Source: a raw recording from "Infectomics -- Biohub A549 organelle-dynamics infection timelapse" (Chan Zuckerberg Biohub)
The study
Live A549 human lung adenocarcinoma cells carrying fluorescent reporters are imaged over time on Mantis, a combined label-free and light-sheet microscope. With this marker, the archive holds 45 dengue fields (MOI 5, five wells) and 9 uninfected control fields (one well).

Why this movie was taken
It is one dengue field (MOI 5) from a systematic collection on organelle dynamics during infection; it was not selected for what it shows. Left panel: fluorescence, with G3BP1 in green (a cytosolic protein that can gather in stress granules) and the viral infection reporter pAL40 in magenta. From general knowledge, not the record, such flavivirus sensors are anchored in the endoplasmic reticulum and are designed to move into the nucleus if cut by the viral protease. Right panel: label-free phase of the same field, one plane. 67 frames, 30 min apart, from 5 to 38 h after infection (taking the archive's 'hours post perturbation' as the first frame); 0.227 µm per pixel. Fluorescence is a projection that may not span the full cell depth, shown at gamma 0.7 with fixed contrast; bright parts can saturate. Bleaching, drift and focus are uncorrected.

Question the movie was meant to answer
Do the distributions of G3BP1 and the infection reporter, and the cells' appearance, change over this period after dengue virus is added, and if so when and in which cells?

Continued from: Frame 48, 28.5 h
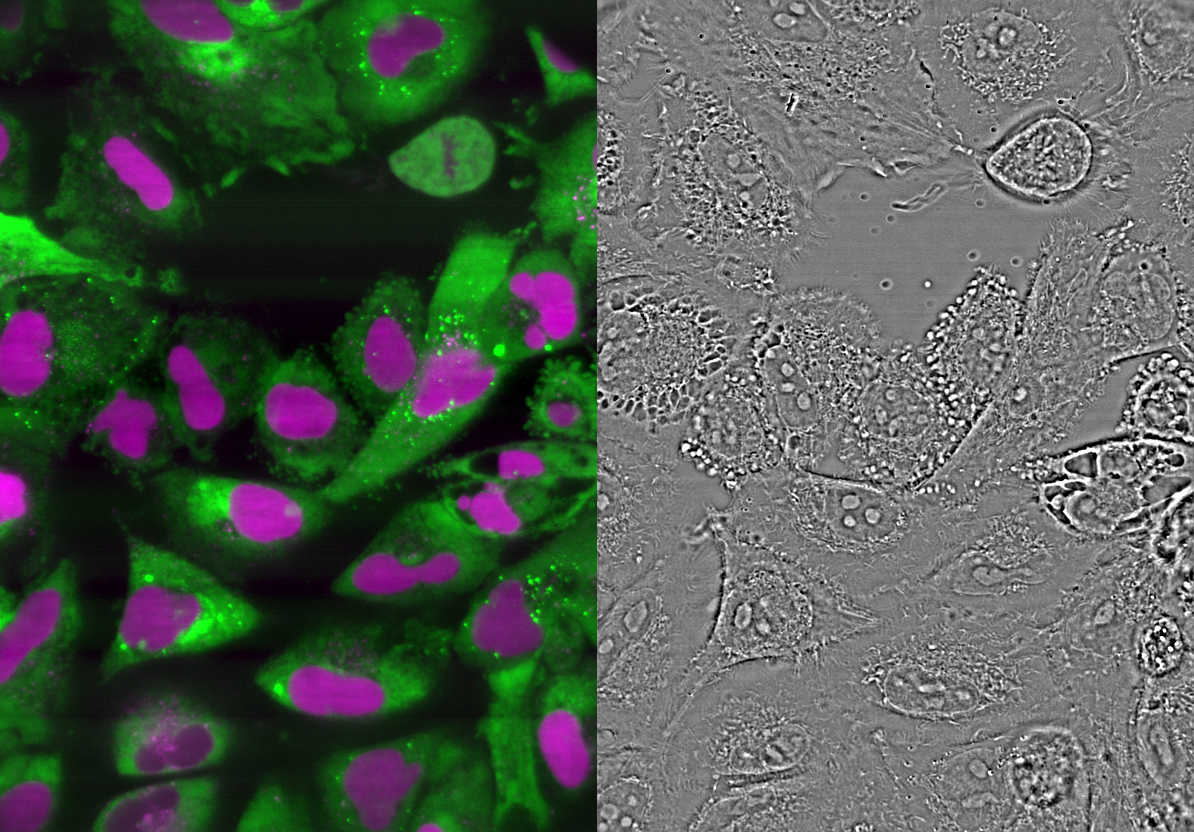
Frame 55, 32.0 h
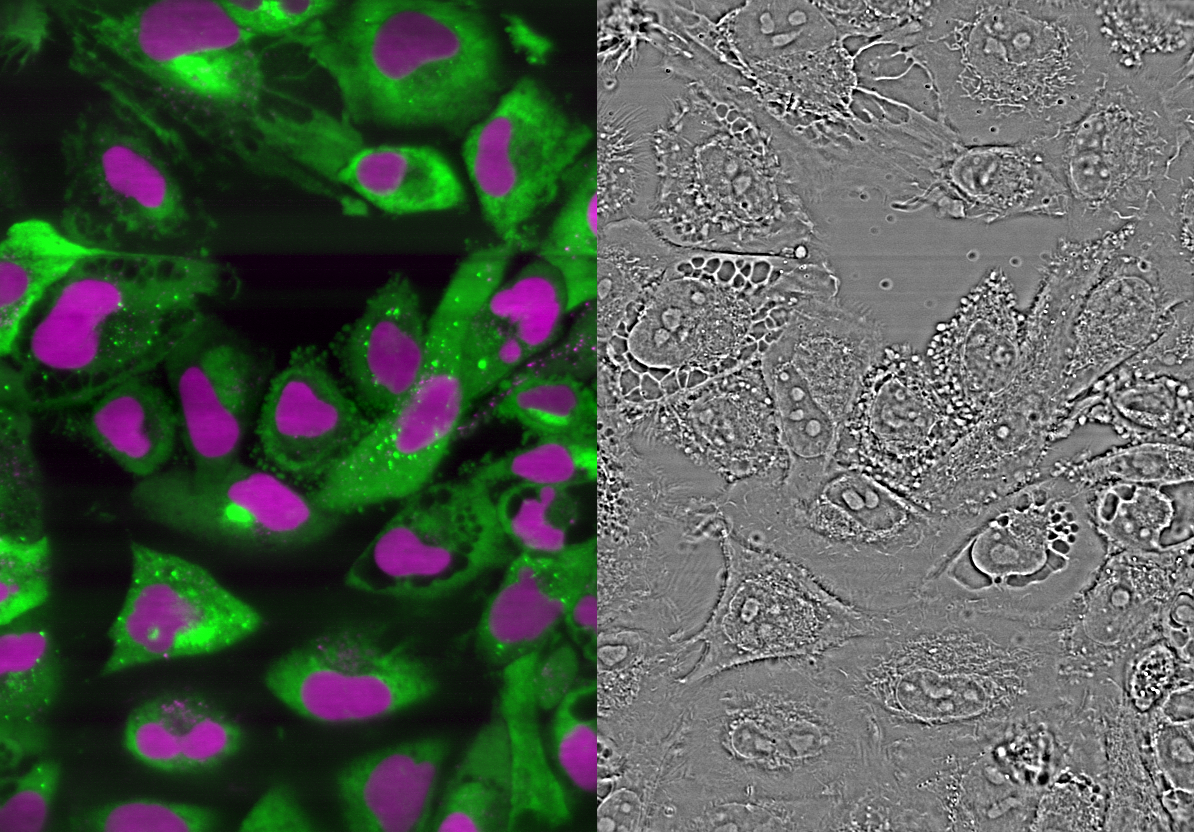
Late reporter release now reaches the bottom lineage that had excluded it. Both apparent daughters of that cell, still dim in the nucleus at 28.5 h, fill strongly by 32.0 h, nuclear signal rising two- to threefold in the upper one as the reporter cluster beside its nucleus thins and that nucleus becomes bilobed. Their division ended by 27.0 h, so mitotic mixing alone is unlikely; delayed viral protease cleavage fits better, though infection remains unconfirmed.

Vacuolation spreads as transient episodes. The cell with the elongated nucleus, left of the central pair, swells with vesicles at 29.5 to 30.0 h and clears by 31.5 h; the upper-left cell peaks around 30.0 to 31.0 h, then partly recovers. The left-edge cell and the dumbbell-nucleus cell remain packed, probably with swollen endosomes, macropinosomes or dilated ER.

In the upper central daughter, vacuoles come and go around 30.0 h while its loose G3BP1 patch compacts into a dense body abutting the nucleus, arguing against mere cytoplasmic thickness. A blebbing daughter at the right likewise forms a dense G3BP1 crescent against its nucleus from 31.0 h. The upper cell's foci largely dissolve, consistent with reversible stress granules. The metaphase cell has divided, and both likely daughters carry nuclear reporter from 29.0 h.

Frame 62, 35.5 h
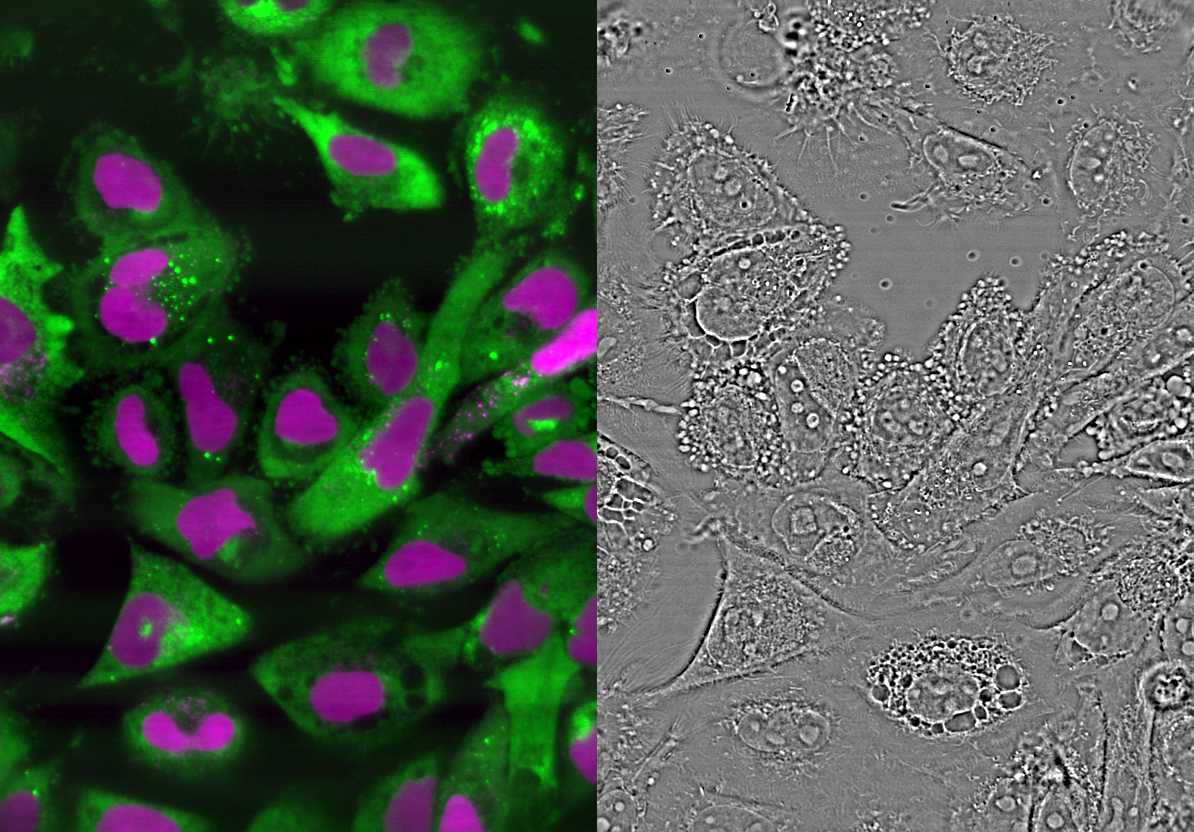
One exposed cell now dies outright, while its neighbours continue reversible stress and vacuole cycles. The cell at the top left, with a reporter-filled nucleus, contracts onto retraction fibres and disperses its reporter by 32.5 h; by 33.0 h it has lost almost all G3BP1 and reporter signal, leaving a ragged remnant and a membrane blister. This abrupt loss of soluble proteins fits plasma-membrane rupture, by lytic death or late apoptosis; its link to dengue is unproven.

The dense G3BP1 body of the upper central daughter dissolves between 33.0 and 34.0 h, so even this compact form is reversible, whereas the crescent in the blebbing daughter at right persists. Conversely, the upper-right cell assembles many perinuclear foci from 35.0 h without visible vacuolation, a good stress-granule candidate. The dumbbell-nucleus cell clears its vacuoles by 34.0 h, while an oval lower cell, whose nucleus filled long before the bottom lineage's, becomes packed with vesicles.

A reporter-filled body beside a lobed nucleus near the right edge, in a different cell from the one with the budded nucleus, fades at 33.0 h, perhaps a micronucleus rupturing. The left-edge cell's nucleus bends around clustered G3BP1 foci.

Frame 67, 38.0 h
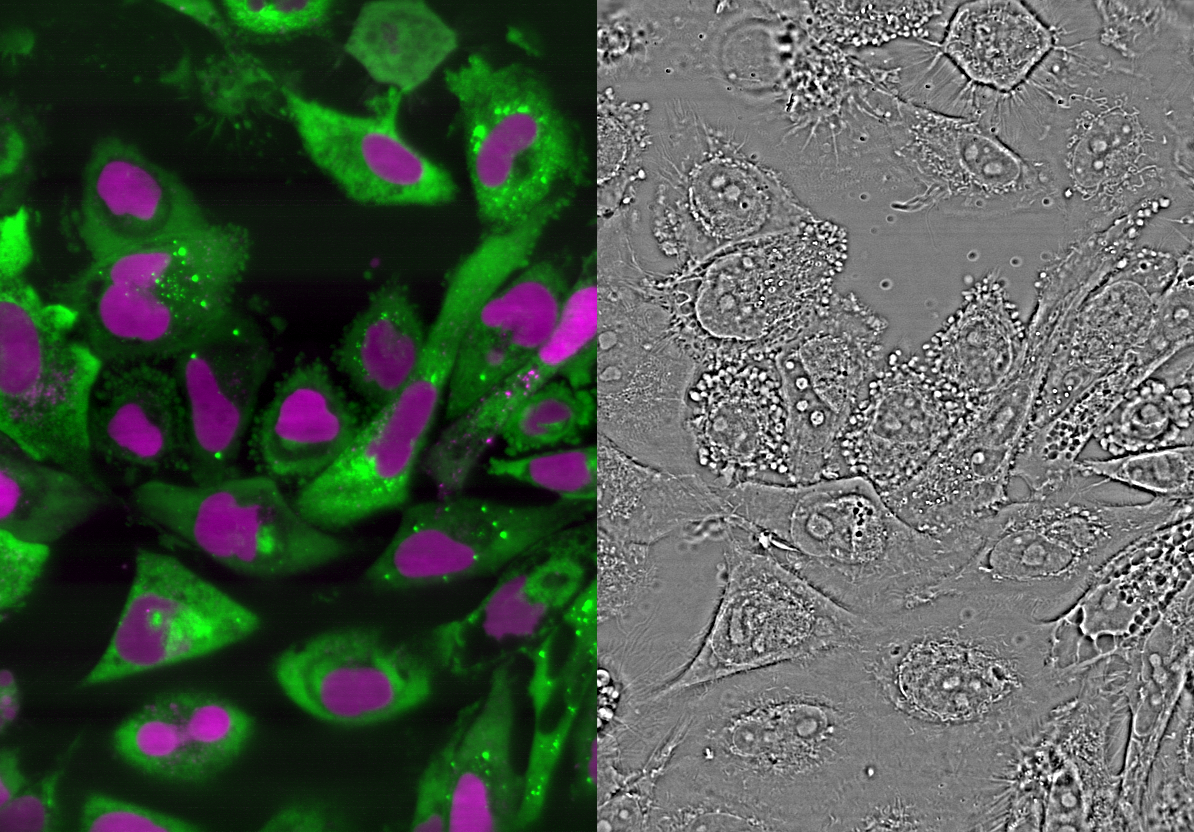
Vacuolation reverses again while G3BP1 foci persist, so the two responses appear separable. The oval lower cell loses most of its packed vesicles between 36.0 and 36.5 h, and the left-edge foci-bearing cell also clears its large rim vacuoles yet keeps its foci. A cell at lower right instead becomes vacuolated. Upper-right perinuclear foci coarsen by 38.0 h, consistent with stress-granule fusion. A spread cell at lower right without detectable sensor goes from smooth G3BP1 at 36.5 h to many sharp foci at 37.0 h, a clear stress-granule candidate. In the upper central daughter, the juxtanuclear G3BP1 patch compacts again beside the irregular nucleus, so this assembly recurs.

The bilobed nucleus of the late-releasing bottom daughter narrows to a thin bridge between two rounded lobes without cell rounding or reporter spilling, suggesting mechanical constriction rather than mitosis. Between 37.5 and 38.0 h the upper cell contracts onto retraction fibres and loses nuclear compartmentation; mitotic entry or early death both fit.

Overall, reporter release began in some cells by about 8.5 h and became widespread, while G3BP1 condensation began near 14.5 h and stayed patchy and largely reversible. Uninfected fields filmed alongside show no such nuclear filling, which supports dengue as its cause.

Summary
Dengue translates its genome at the ER, where its protease should release the anchored reporter into the nucleus; stalled translation can drive G3BP1 into stress granules. At 5 h most cells have reporter puncta, reporter-poor nuclei and smooth cytoplasmic G3BP1. Nuclear reporter rises in some undividing cells from about 8.5 h, strikingly in the migrating cell by 11 h, and fills most nuclei by 19.5 h: evenly filled nuclei grow from about 1% of the cell area at 5 h to 11% by 12.5 h and 15% by 17.5 h. The bottom lineage lags until 28.5 to 32 h. Reporter-filled cells still crawl and divide, and their daughters rapidly rebuild filled nuclei, probably by re-importing soluble reporter.

G3BP1 foci appear from 14.5 h in a minority of cells, then dissolve and recur, as stress granules can; some cells instead form a juxtanuclear body. From about 23.5 h vesicles swell and clear in several cells, while others bleb persistently. A few cells apparently die, one losing its soluble proteins abruptly by 33 h. Most remain attached at 38 h, so the population survives while its organisation becomes increasingly abnormal.

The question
Yes for all three, with different strength. Reporter relocation is clearest: compare 5.0, 11.0 and 19.5 h, with the lagging lineage still dark at 26.5 h. Three uninfected fields never show it (filled nuclei at most about 2% of cell area to 38 h), a dengue field from another well fills over the same hours, and the onset matches the roughly 8 h seen with a similar sensor (PMC9640912). So infection is the likely cause, although all three control fields share one well and no independent viral marker confirms single cells; mitotic mixing still confuses daughters. G3BP1 changes later, in fewer cells; foci are visible at 19.5, 26.5 and 38.0 h. Similar foci and juxtanuclear bodies arise in the other dengue field, while spots decline in the controls, though some may be blebs or reporter bleed-through. Many filled cells stay diffuse, so nuclear reporter does not predict foci; cells without detectable sensor also form them, but cannot reveal whether they are infected. Such patchiness fits dengue usually suppressing stress granules (PMC5225315). Packed vesicles come late in both dengue fields and were not seen in the control frames compared. Blebs and lobed or paired nuclei also occur in uninfected cells, so alone they are not signs of infection.

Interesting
1. Juxtanuclear G3BP1 compacts, loosens and recurs beside bent nuclei (22 to 38 h). It could be gathering at replication membranes, an aggresome or merged granules; in other work untranslated RNAs of related flaviviruses condense with G3BP1 (PMC10830107). The recurrence is fairly certain, the identity is not. Staining for double-stranded RNA, NS3, poly(A) RNA and Golgi, plus cycloheximide, which dissolves stress granules, would separate these.

2. Cells pack with vesicles and then clear them, mostly within hours, without dying. This could reflect endosomal swelling, macropinocytosis or ER dilation; Zika virus induces ER-derived vacuoles, but those end in death (PMC6971992). Reversibility is clear, the cause is not. Dextran uptake and Rab5, LAMP1 or ER-membrane markers in dengue and uninfected cells would test it.

3. Nuclei become deeply lobed, budded or bridged, and one at 26.5 to 27 h loses and regains reporter without visible division. This suggests envelope rupture and repair, with moderate confidence; missed mitosis or tumour-cell instability could contribute, since control nuclei can also be lobed. Imaging lamin, chromatin and a cGAS rupture marker in infected and uninfected cells would tell.

